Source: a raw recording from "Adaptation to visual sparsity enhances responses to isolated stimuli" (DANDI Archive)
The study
The authors image genetically targeted neurons of the optic lobe in living, head-fixed flies viewing light and dark patterns, and ask whether and how ON- and OFF-pathway neurons adapt to stimulus sparsity, that is, whether contrast changes are rare and isolated or dense.

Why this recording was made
It is one of many in the collection, not chosen for its content, and may be uneventful. Mi1 neurons (ON-pathway medulla cells) in a female fly, 2-7 days old, express GCaMP6f (brighter = more calcium) and the light-gated activator Chrimson (genotype listed as +;UASGC6f_UAS-ChrimsonR;R19F01_+). Top: fluorescence. Bottom: change from each pixel's median in this clip (grey none, white brighter, black dimmer). One optical plane; one minute, starting 1.3 min into a 10 min recording; three raw frames averaged per frame, about 0.36 s apart (timing inferred, approximate). Smoothed, background-subtracted, fixed contrast; no motion or bleaching correction by the movie's makers. Speckle is photon noise; paired black and white edges may be tissue motion; faint stripes may be stray stimulus light. Stimuli, any activating light and their times are not recorded. Scale unknown; orientation may be rotated or mirrored.

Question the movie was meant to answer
Does Mi1 calcium change over this minute, when, where, and together or separately across the field?

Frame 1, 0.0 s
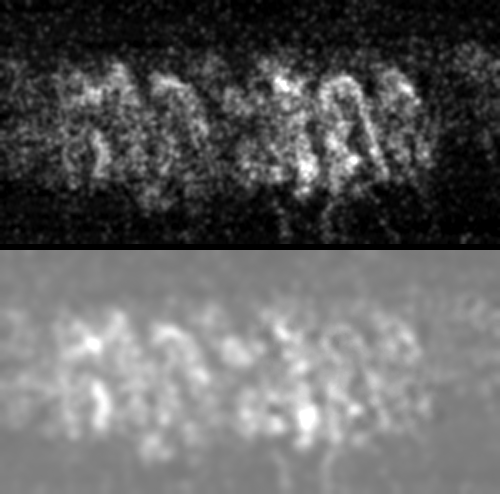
Mi1 neurons are columnar cells of the fly medulla, one per visual column, so neighbouring arbors sample neighbouring points in space. From other work, the lamina neuron L1 releases glutamate, which inhibits Mi1. Brightening hyperpolarises L1 and lifts that inhibition, so Mi1 depolarises to ON contrast, calcium enters, and its cholinergic output drives T4 motion detectors. The study asks whether such responses rescale when contrast changes are rare or dense. GCaMP6f follows this calcium within a fraction of a second; Chrimson would let light depolarise Mi1 directly, though whether it was used here is unknown.

Here a row of Mi1 arbors spans the plane, with arched processes, brighter swellings near both edges of the band and thin neurites leaving on one side. These could be the M1 and M5 arbors with axons heading deeper, but the layer cannot be confirmed.

Calcium is already elevated at the start: most of the arbors sit above their own clip median, across many columns, most strongly in a few swellings and one short process. The rise is shared but uneven. It might be the peak or tail of a light response, spontaneous activity or Chrimson drive; a slow fall from bleaching would also make the first frame look high. The next frames should separate these.

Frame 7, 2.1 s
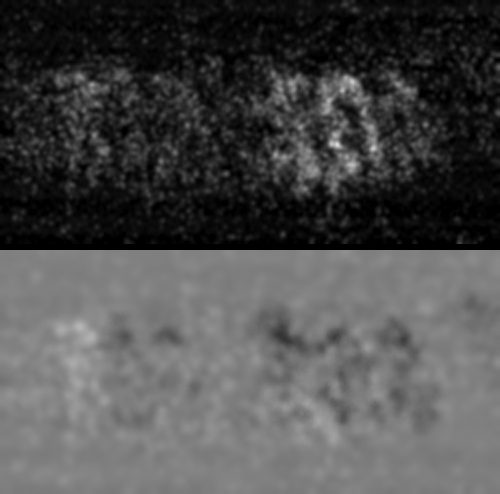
Mi1 calcium falls, rebounds and falls again within about two seconds, so the high start was not just bleaching. By 0.7 s the neurite-bearing group is only about 1.2 times its median, while the far half is still 1.5 to 2.8 times. At 1.1 s the columns away from the neurite-bearing group rise again, to about three times median, while that group's outermost column dips to about 0.7. By 1.4 s the group has recovered, with its deep swelling brightest, and by 2.1 s most arbors are at or below baseline.

These neighbouring columns are partly out of step, as expected if each Mi1 follows local contrast: brightening lifts L1's inhibition at some columns before others. One such sequence cannot show a moving stimulus, and spontaneous activity or Chrimson drive remain possible.

The thin neurites fade, return and fade again with the group above them, as calcium entering whole cells would predict, and the arches stay in the same place throughout. Movement therefore explains little of this. The darkening along one edge of the arbors at 2.1 s is still weak evidence for layer-specific calcium loss, because it lasts a single frame.

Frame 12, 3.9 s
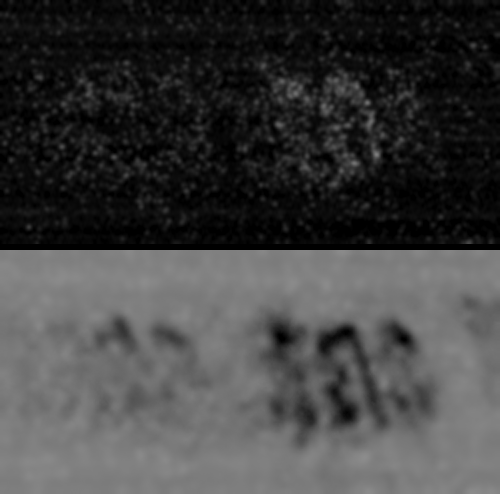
Mi1 calcium recovers briefly, then falls across the row to the lowest level so far. Around 2.8 s the neurite-bearing group is back near its median and the far half is slightly above. The group starts to dip by 3.2 s, and by 3.9 s its swellings at both edges and the thin process joining them are only about 0.3 of median. The columns at the other end fall just as steeply in proportion, to about 0.3 to 0.45; they look less changed only because they are fainter to begin with.

The loss now follows whole arbors, which argues against the layer-specific drop that seemed possible earlier. All columns decay together with a time constant just under a second, which fits calcium clearance plus GCaMP6f decay once drive stops. Darkening could do this: L1 would depolarise, release more glutamate and inhibit Mi1. Waning spontaneous or Chrimson drive would look similar.

The tall arch stays recognisable and in place as it dims, so the cells are losing signal where they stand rather than moving away. The arbors look grainier mainly because fewer photons remain.

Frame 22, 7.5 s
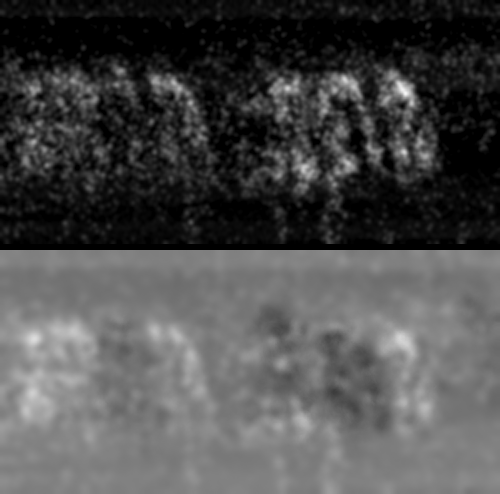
Mi1 calcium probably falls to its resting floor across the whole row, then returns column by column. From 4.6 to 5.7 s the neurite-bearing group is at about a tenth of its median and the far half at about a fifth. The tall arch can still be traced faintly, in its usual place, at 4.3 and 4.6 s, so the cell dims where it stands. Inhibition from L1 in every column, as widespread darkness would produce, fits this best. So deep a fall does not need defocus: in another Mi1 recording from this study the signal between responses drops to 5 to 8% of its peak. Around 5 to 6 s too few photons remain to exclude a small shift in depth.

Recovery starts with the row's two ends and the patch beyond the neurite-bearing group, between 6.4 and 7.1 s, while the central arch is still at 0.2 to 0.45 of median. By 7.5 s the far end is almost three times its median, the outermost neurite-bearing column is well above its own, and the central arch has reached only 0.7. A common change in illumination or detection could not restore columns at different times. Light returning first to the columns viewing the two ends could do so.

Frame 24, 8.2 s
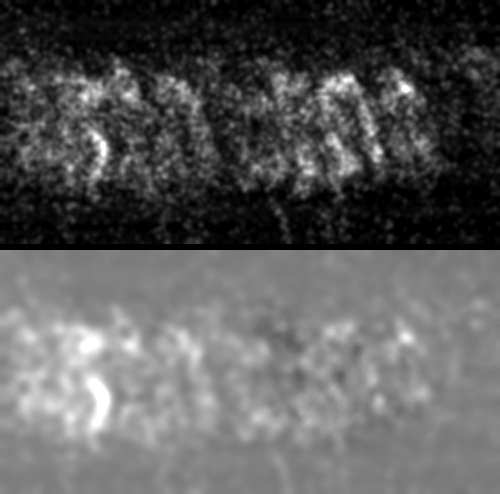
Mi1 calcium is now above median across most of the row, most strongly at the end farthest from the neurite-bearing columns. At 7.8 s only the far end is strongly raised, near four times median. By 8.2 s it exceeds four, its inner neighbours have risen to about three, the arch beside the gap to about two, and the neurite-bearing group only slightly above one. An ON input covering the far columns, and perhaps spreading inward, could produce this gradient by relieving L1's inhibition there first.

One bright, curved process stands out at the far end at 8.2 s, with a swelling near the opposite edge of the band. It reaches about five times its median while the surrounding arbors reach about four and a half, so it is mostly part of a column-wide rise rather than a lone event. If process and swelling belong to one Mi1, depolarisation spreading through the cell would raise both. The process's sudden sharpness leaves room for a small focus contribution.

The central arch has recovered from 0.7 to about 1.2 times its median, so its lag behind the row's ends was brief.

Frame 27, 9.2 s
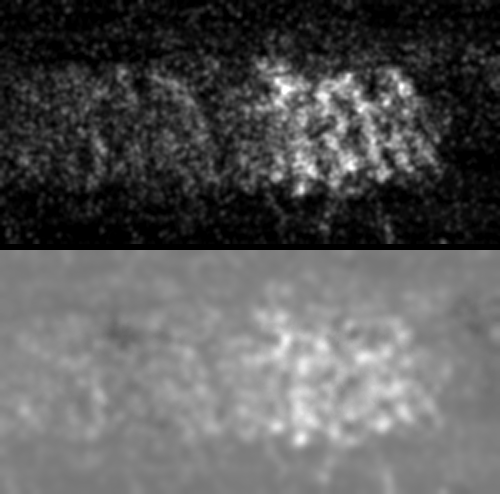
Mi1 calcium now rises in sequence along the row, from the columns farthest from the neurite-bearing group towards that group, in about a second. The far end peaks at 8.2 s. At 8.5 s its outermost columns are already falling while their inner neighbours peak at about three times median. By 8.9 s the peak has reached the arch beside the gap, and by 9.2 s the neurite-bearing group, as the first half settles. Because Mi1 is retinotopic, a bright edge or bar crossing the visual field could do this, relieving L1's inhibition column by column. The 1.1 to 1.4 s sequence ran in the same direction, but the stimulus is unrecorded. Uniform Chrimson drive fits poorly.

Thin neurites beneath the active columns show up as the rise reaches them, as calcium entering whole cells would predict. The arches hold their positions throughout, so a tilting focal plane is unlikely to be the main cause. The bright curved process at 8.2 s fades over the next three frames in step with the arbors around it, which favours a calcium signal shared by its column over a process slipping in and out of focus.

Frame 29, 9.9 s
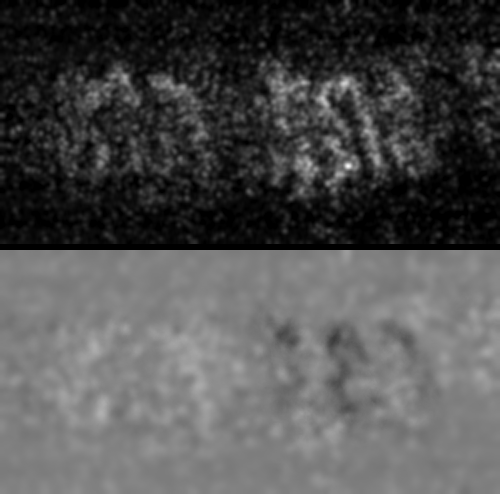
Mi1 calcium falls again in the neurite-bearing columns, ending the rise that crossed the row. The group drops sharply by 9.6 s, with its inner edge, next to the middle of the row, dipping first while the outer columns stay raised. The patch beyond the group, below its median at 9.2 s, doubles it at 9.6 s and is still raised at 9.9 s, when the group's inner and tall columns have slipped below median. So the wave appears to pass through the group and into the next columns, as expected if a bright feature moves on and L1's inhibition returns behind it. A fall within about 0.7 s is compatible with GCaMP6f decay.

The tall arch stays recognisable, sharply outlined and in place as it dims, which favours calcium loss over defocus. The thin neurites fade too, as whole-cell calcium decline would predict. The dimming is patchy, with faint brightening along the group's deep edge, so small tissue shifts may add to it.

The opposite half of the row stays mildly above median, so these columns remain out of step.

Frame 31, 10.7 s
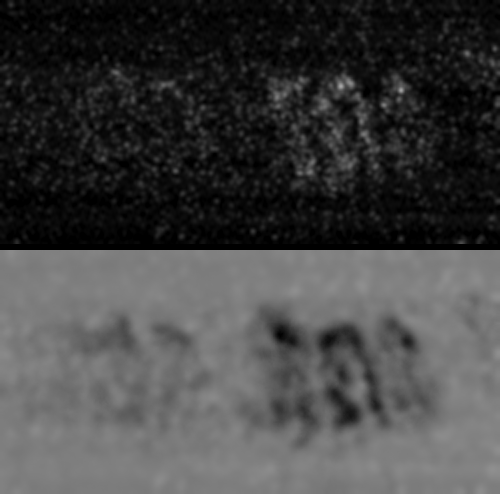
Mi1 calcium now falls across the whole row, probably because drive is withdrawn from every column together. By 10.3 s the half farthest from the neurite-bearing group has swung from mildly above to below its median, and by 10.7 s it is at about half of it. The group darkens along its arches and swellings at both edges to about 0.4, and the patch beyond it fades too.

The columns share an exponential decline with a time constant of roughly 0.6 to 0.8 s, as calcium clearance and GCaMP6f decay would give. Widespread darkening that restores L1's inhibition everywhere would do this; an end to shared spontaneous or Chrimson drive would look the same. The tall arch remains traceable in its usual place at 10.3 and 10.7 s, and only becomes grainier as photons run out, so there is no need to invoke a shift in focus.

The drop resembles the fall that began near 3 s, almost seven seconds before. A stimulus that repeats is therefore possible, though two events do not establish a cycle.

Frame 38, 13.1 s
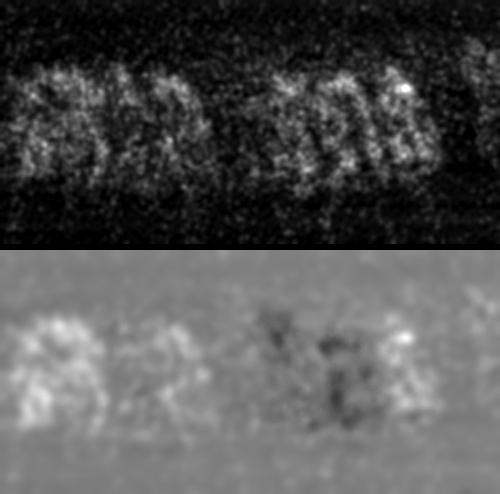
Mi1 calcium probably reaches its floor a second time and then returns in the columns at the two ends of the row first. At 11.4 s both halves are at about 0.1 to 0.2 of median. The tall arch and inner column can still be traced at 11.0 to 11.7 s, dim but in their usual places with dark interiors, so these cells have lost calcium rather than left the focal plane. Sustained inhibition from L1 in darkness would do this.

By 12.1 s faint signal returns at the two ends of the row and in the patch beyond the neurite-bearing group. By 12.4 s the far-end columns jump to about 2.5 times median and the outermost neurite-bearing column passes its own, while the central arch is still near 0.4. At 13.1 s these end columns are 3.4 and 1.7 times median, and the arch has reached 0.8.

The earlier recovery, about six seconds before, had this same order. A repeated visual stimulus that lights different columns at different times would explain both the shared fall and the repeatable, uneven return. One swelling in the outermost neurite-bearing column brightens sharply with the rest of its arbor, as a column-local response would.

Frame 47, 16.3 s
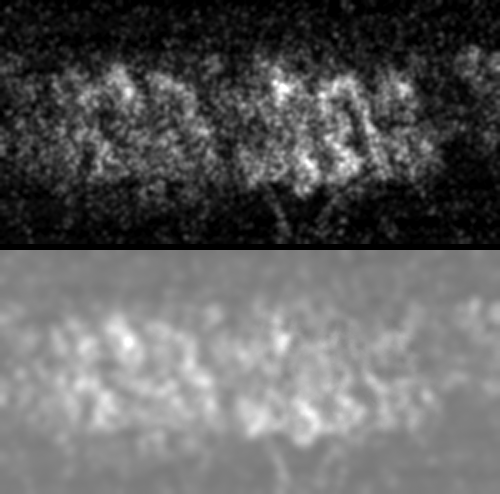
Mi1 calcium probably rises across the whole row between 15.6 and 16.3 s, after a quieter spell. The far half reaches about 2.5 times its median and the neurite-bearing group about 1.5, most strongly in swellings near both edges of the band. The thin neurites brighten too, as expected if calcium enters whole cells. The tall arch keeps its outline and dark interior. A broad brightening that relieves L1's inhibition in many columns could do this, as could Chrimson drive or shared spontaneous activity. The far half looks diffuse, so some depth shift may contribute there.

Before this, the columns settle to different levels. The far end stays at two to three times its median throughout, the tall arch hovers near its own, and the columns around the gap climb gradually to about twice theirs. The outermost neurite-bearing column stays raised until 14.9 s, along a whole process, while the adjacent arch does not, then drops by 15.3 s. Neighbours holding such different levels for two seconds support column-local calcium signals.

A new fade soon would strengthen the case for a recurring stimulus.

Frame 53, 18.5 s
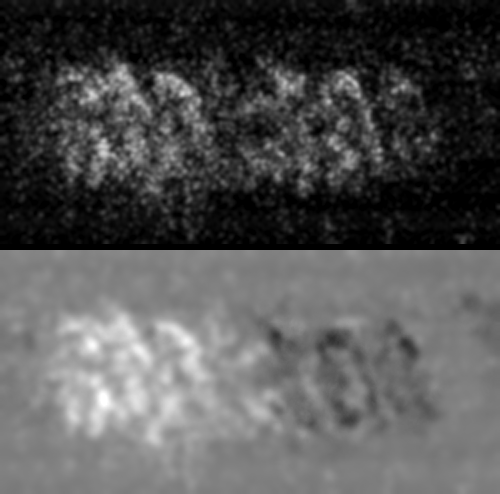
Mi1 calcium rises in sequence along the row, this time from the patch beyond the neurite-bearing group towards the far half. The shared rise first subsides by 17.4 s, when the group's inner column dips while the patch peaks at almost three times its median and the outermost column is raised. The whole group peaks at 17.8 s, the arch just across the gap at 18.1 s, and the next far columns at 18.5 s, as the group falls below median and the patch fades. An ON feature crossing the visual field, relieving L1's inhibition column by column, could produce this. It runs opposite to the 8.2 to 9.6 s sequence, which also ended in the patch, as would happen if motion direction varied, but stimuli are unrecorded.

Neurites brighten beneath the active columns and fade with them, and the tall arch stays recognisable, favouring whole-cell calcium over defocus. A tilting plane could add to the change but would not readily move a peak smoothly through five positions.

The whole-row fade that a six-second cycle predicted near 17.5 s did not come, weakening that idea.

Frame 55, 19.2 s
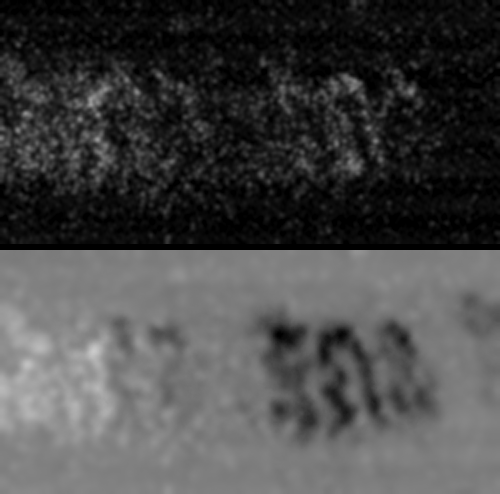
Mi1 calcium keeps rising outward, as the sequence that began beyond the neurite-bearing group reaches the far end of the row. At 18.8 s the far-end columns reach over three times their median while the arch nearest the gap is already settling. By 19.2 s only the outermost edge is still at its peak, and that arch has dropped to about 0.6. The neurite-bearing group darkens steadily along whole arbors, to about 0.3 of median, with the tall arch still recognisable, as expected if L1's inhibition returns behind a passing ON feature. The group decays with a time constant near 0.8 s, in keeping with calcium clearance and GCaMP6f kinetics.

The arches move a little sideways together but keep their shape, so a small tissue shift accompanies the wave without producing it. The newly raised territory looks like a diffuse mesh, which leaves some uncertainty about which cells lie there. A curved process flares at 18.8 s, in the same place as at 8.2 s, and rises and falls by about the same factor as the arbors around it. A fixed process brightening each time its columns are active points to calcium more than to focus.

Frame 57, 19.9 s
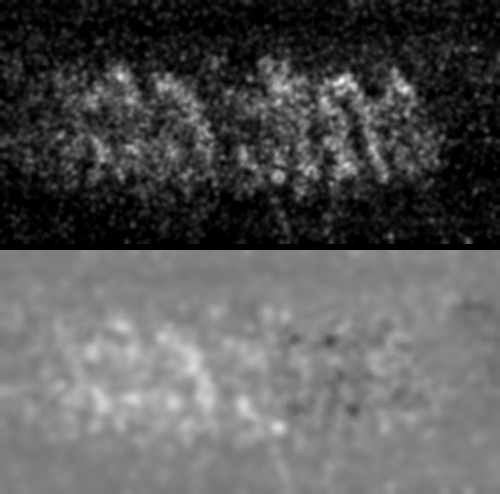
Mi1 calcium probably rises briefly in almost every column except the far end. From 19.5 to 19.9 s the neurite-bearing group climbs from about half of its median to slightly above it, and the columns from the gap into the far half reach about twice theirs, all within one or two frames. The thin neurites, nearly dark at 19.2 s, reappear strongly, as whole-cell calcium entry would predict. A brightening over much of the visual field, relieving L1's inhibition in many columns at once, could do this; spontaneous or Chrimson drive remain possible.

The far end moves the other way, continuing to fall from its 19.2 s peak, as expected of columns the earlier wave reached last and left last. That fits calcium decaying there while distinct arbors elsewhere brighten.

The small sideways displacement of the arches has also gone by 19.9 s, so movement contributes to fine changes in outline. The arch bordering the gap rises along its whole length, together with a round swelling at the band's deep edge. The swelling's abrupt appearance could be a process entering focus; if these columns fade while their outlines hold, calcium becomes likelier.

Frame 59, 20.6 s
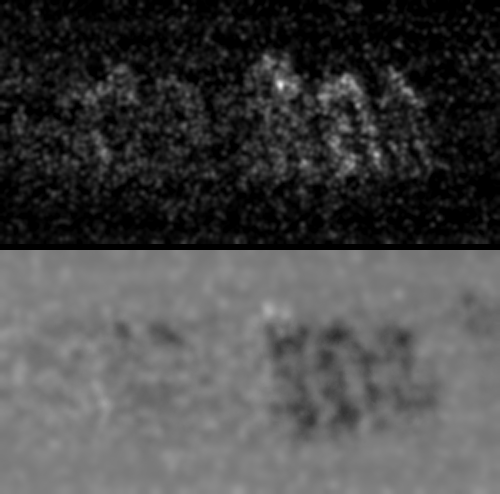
Mi1 calcium probably falls across the whole row together. Over about 0.7 s, the columns on the far side of the gap drop from about twice median to about or below it, while the neurite-bearing group drops from just above median to about 0.55. The two halves keep their difference as both decline, so this looks like a shared loss of drive rather than another sequence along the row. Widespread darkening could do this by restoring L1's inhibition in many columns; waning Chrimson or spontaneous drive would also fit, and the pace is compatible with GCaMP6f decay.

The arch bordering the gap dims with its outline still traceable at 20.2 s, and the tall arch stays sharp at 20.6 s, both favouring calcium loss. However, the round deep swelling vanishes within one frame, so it was probably a focus effect. Brightening just outside the group's inner column, beside darkening within it, also suggests a small tissue shift. The fall is shallower than those near 4 and 11 s, as if drive had paused only briefly.

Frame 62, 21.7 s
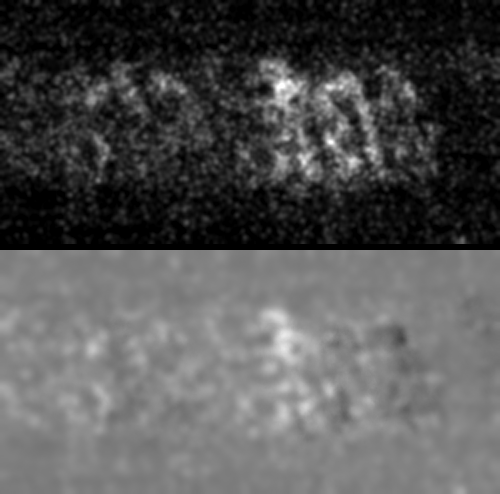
Mi1 calcium probably rebounds in the neurite-bearing group, most strongly in its inner column beside the gap. The group stays at about half of its median at 20.9 s, with the tall arch still traceable, then nearly recovers within one frame. By 21.7 s the inner column is about 1.5 times its median from the swellings at one edge of the band to those at the other, as a whole-cell calcium rise would produce, while the tall arch is slightly raised and the outermost column remains slightly low. The far half also rises, to about 1.3 to 1.7 times median. Renewed brightening could relieve L1's inhibition in this way, reaching the outermost column later or less strongly; Chrimson or spontaneous drive remain possible.

The neurites brighten again with the group, and the arches recover in place, so the 20.6 s dip and this rebound both look like calcium. Movement still adds a little: the inner column's strongest brightening extends into the spot just outside it that was already raised at 20.6 s. If the outermost column rises next, a sequence along the row becomes likelier.

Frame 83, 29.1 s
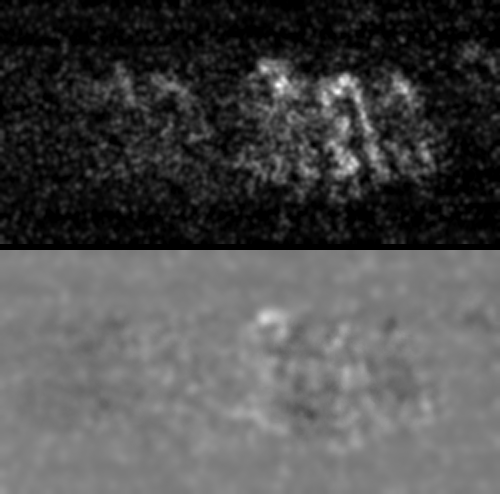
Mi1 calcium changes slowly over these seven seconds, without another sequence along the row or any of the large, fast swings that came before. The inner neurite-bearing column stays raised along most of its length until about 24 s, then settles to median by 25 s. The tall arch dips to about 0.85 around 25 s and is back at median by 27 s. The outermost column falls further, to about 0.55 near 26 s, before recovering. The far half drifts from mildly raised to slightly low. The outermost column does not rise after the inner one, so the sequence I suggested at 21.7 s is not supported.

Recovery over seconds is slower than GCaMP6f decay would impose, so drive to these cells now changes slowly, or the tissue drifts slightly in depth. The loss of fast swings in every column at once suggests that the input changed, perhaps to a different or sparser stimulus, but none is recorded.

By 29.1 s the inner column's raised signal is mostly confined to one swelling's outer edge, beside slight darkening. The arches show no lasting sideways shift, so this may be one process at a slightly different depth or a small local calcium rise.

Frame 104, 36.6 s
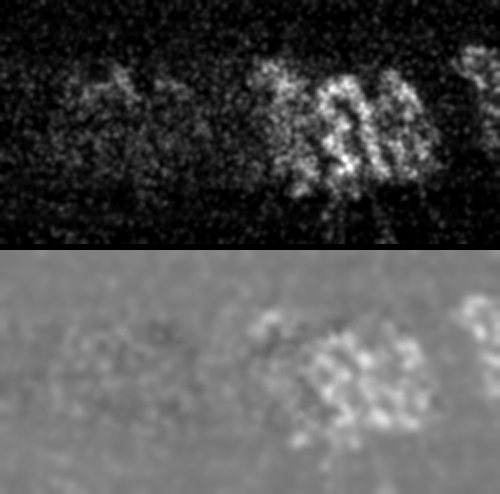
Mi1 calcium probably rises in the neurite-bearing group and in the patch beyond it, while the far half stays near median. Little changes until 31.6 s, apart from a dip in the inner column. At 32.7 s paired bright and dark edges along the arches show a brief sideways tissue shift, which has reversed by the next frame. The tall arch begins to brighten by 34.4 s, and at 35.1 s the whole group and the patch step up together. By 36.2 s the tall arch and outermost column are about 1.5 times median and the patch about three times. At 36.6 s the inner column is briefly back near median, and the patch stands out as a bright arbor, probably another Mi1 column.

Thin neurites reappear beneath the raised arches, as whole-cell calcium entry would predict. A lasting ON input, relieving L1's inhibition locally, could explain this; uniform Chrimson drive fits less well. The arches hold their positions and shape through the rise, arguing against a sideways shift as its cause. Other Mi1 recordings from this study also show rises lasting many seconds in some columns. A small change in depth could still exaggerate the patch.

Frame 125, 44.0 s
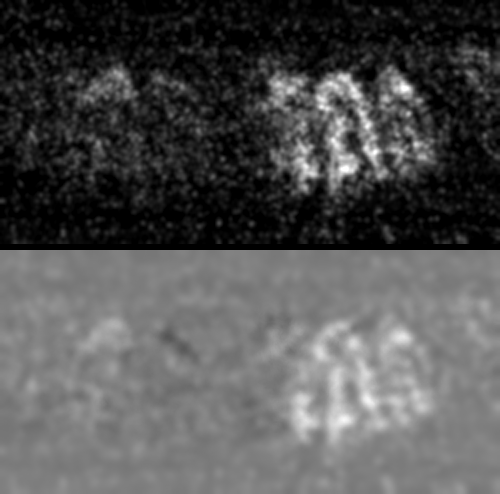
Mi1 calcium probably stays elevated in the neurite-bearing group throughout these seven seconds. The inner column joins within a second of its low point at 36.6 s, brightening at both edges of the band. The tall arch and outermost column hold at about 1.4 to 2 times median. The inner column instead waxes and wanes, high near 37.6 s, almost at median by 40.1 s and high again from 40.8 to 41.5 s. The far end of the row shows brief rises near 37.3 and 41.5 to 41.9 s, close to these peaks. By 43.0 s the arch beside the gap falls to about 0.4 of its median while the group stays high. Such differences between neighbours fit uniform Chrimson drive poorly.

In other recordings Mi1 calcium rises transiently at a 5 s light step and decays to a plateau within 2 s (PMC6845231). A rise this long and uneven could therefore be a plateau with repeated local ON inputs on top, rather than one passing edge.

The patch beyond the group stays bright until about 42 s, then fades while the group remains high, probably a column-specific decline. The arches keep their places, but a small change in depth could add to the patch's fading.

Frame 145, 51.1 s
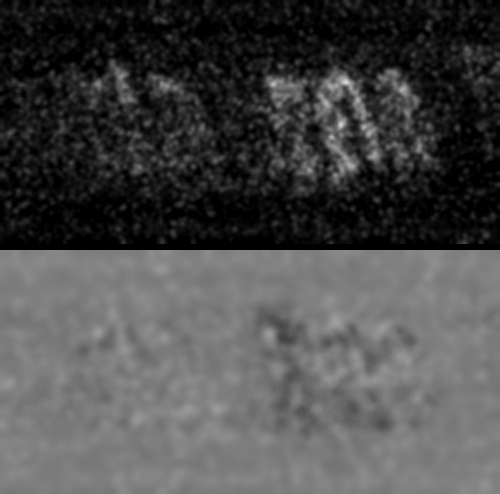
Mi1 calcium in the neurite-bearing group probably stays high until about 49.7 s, then falls below median by 51.1 s, ending roughly 14 s of elevation. The plateau is uneven: the group weakens between 45.4 and 46.5 s and is strong again at 47.6 s, when most of the far half and the patch beyond the group also rise. Repeated ON inputs, each briefly lifting L1's inhibition, would explain such a refreshed plateau better than one step; fluctuating spontaneous drive or focus could too.

The inner column falls first. By 50.1 s it is below median while the tall arch and outermost column retain some signal, and a second later all three are low and the patch has faded. The tall arch stays sharp and in place, with its interior still dark, favouring calcium loss over defocus.

The arch beside the gap behaves differently from its neighbours. It stays at about 0.3 to 0.6 of its median through 46.5 s and nearly recovers at 47.6 s together with the group's second rise. A local loss and return of ON drive could do this, though a shift of that one process in depth would also darken it.

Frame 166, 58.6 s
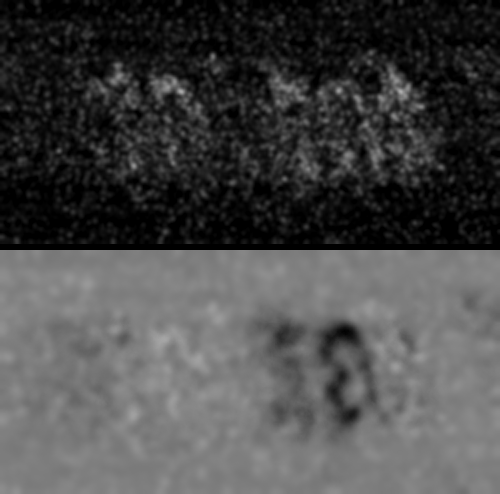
The tall-arch Mi1 dims steadily in place, so its calcium probably declines, although a small change in depth may contribute. Its signal falls from about 0.9 of median at 51.1 s to about 0.4 by 55.7 s, then stays there. When neighbouring frames are averaged, both limbs can still be traced at 57 to 58.6 s, in the same position, and its interior remains as dark relative to the limbs as before. The mesh-like look of single frames comes mainly from having few photons. Persistent inhibition of this column by L1, or the loss of a local ON input, would lower calcium throughout one Mi1 in this way.

The neighbours behave differently. The inner column falls to about 0.4 near 53.5 s and recovers only partly. The outermost column stays moderately low, then returns to median near 57.5 s with a bright superficial swelling. The far half is near median or mildly raised in the arch beside the gap. Such differences are expected if each column follows its own patch of the visual field.

The decline takes several seconds, slower than GCaMP6f decay, so drive must be waning gradually or the plane drifting slightly. A calcium-independent marker would be needed to separate these.

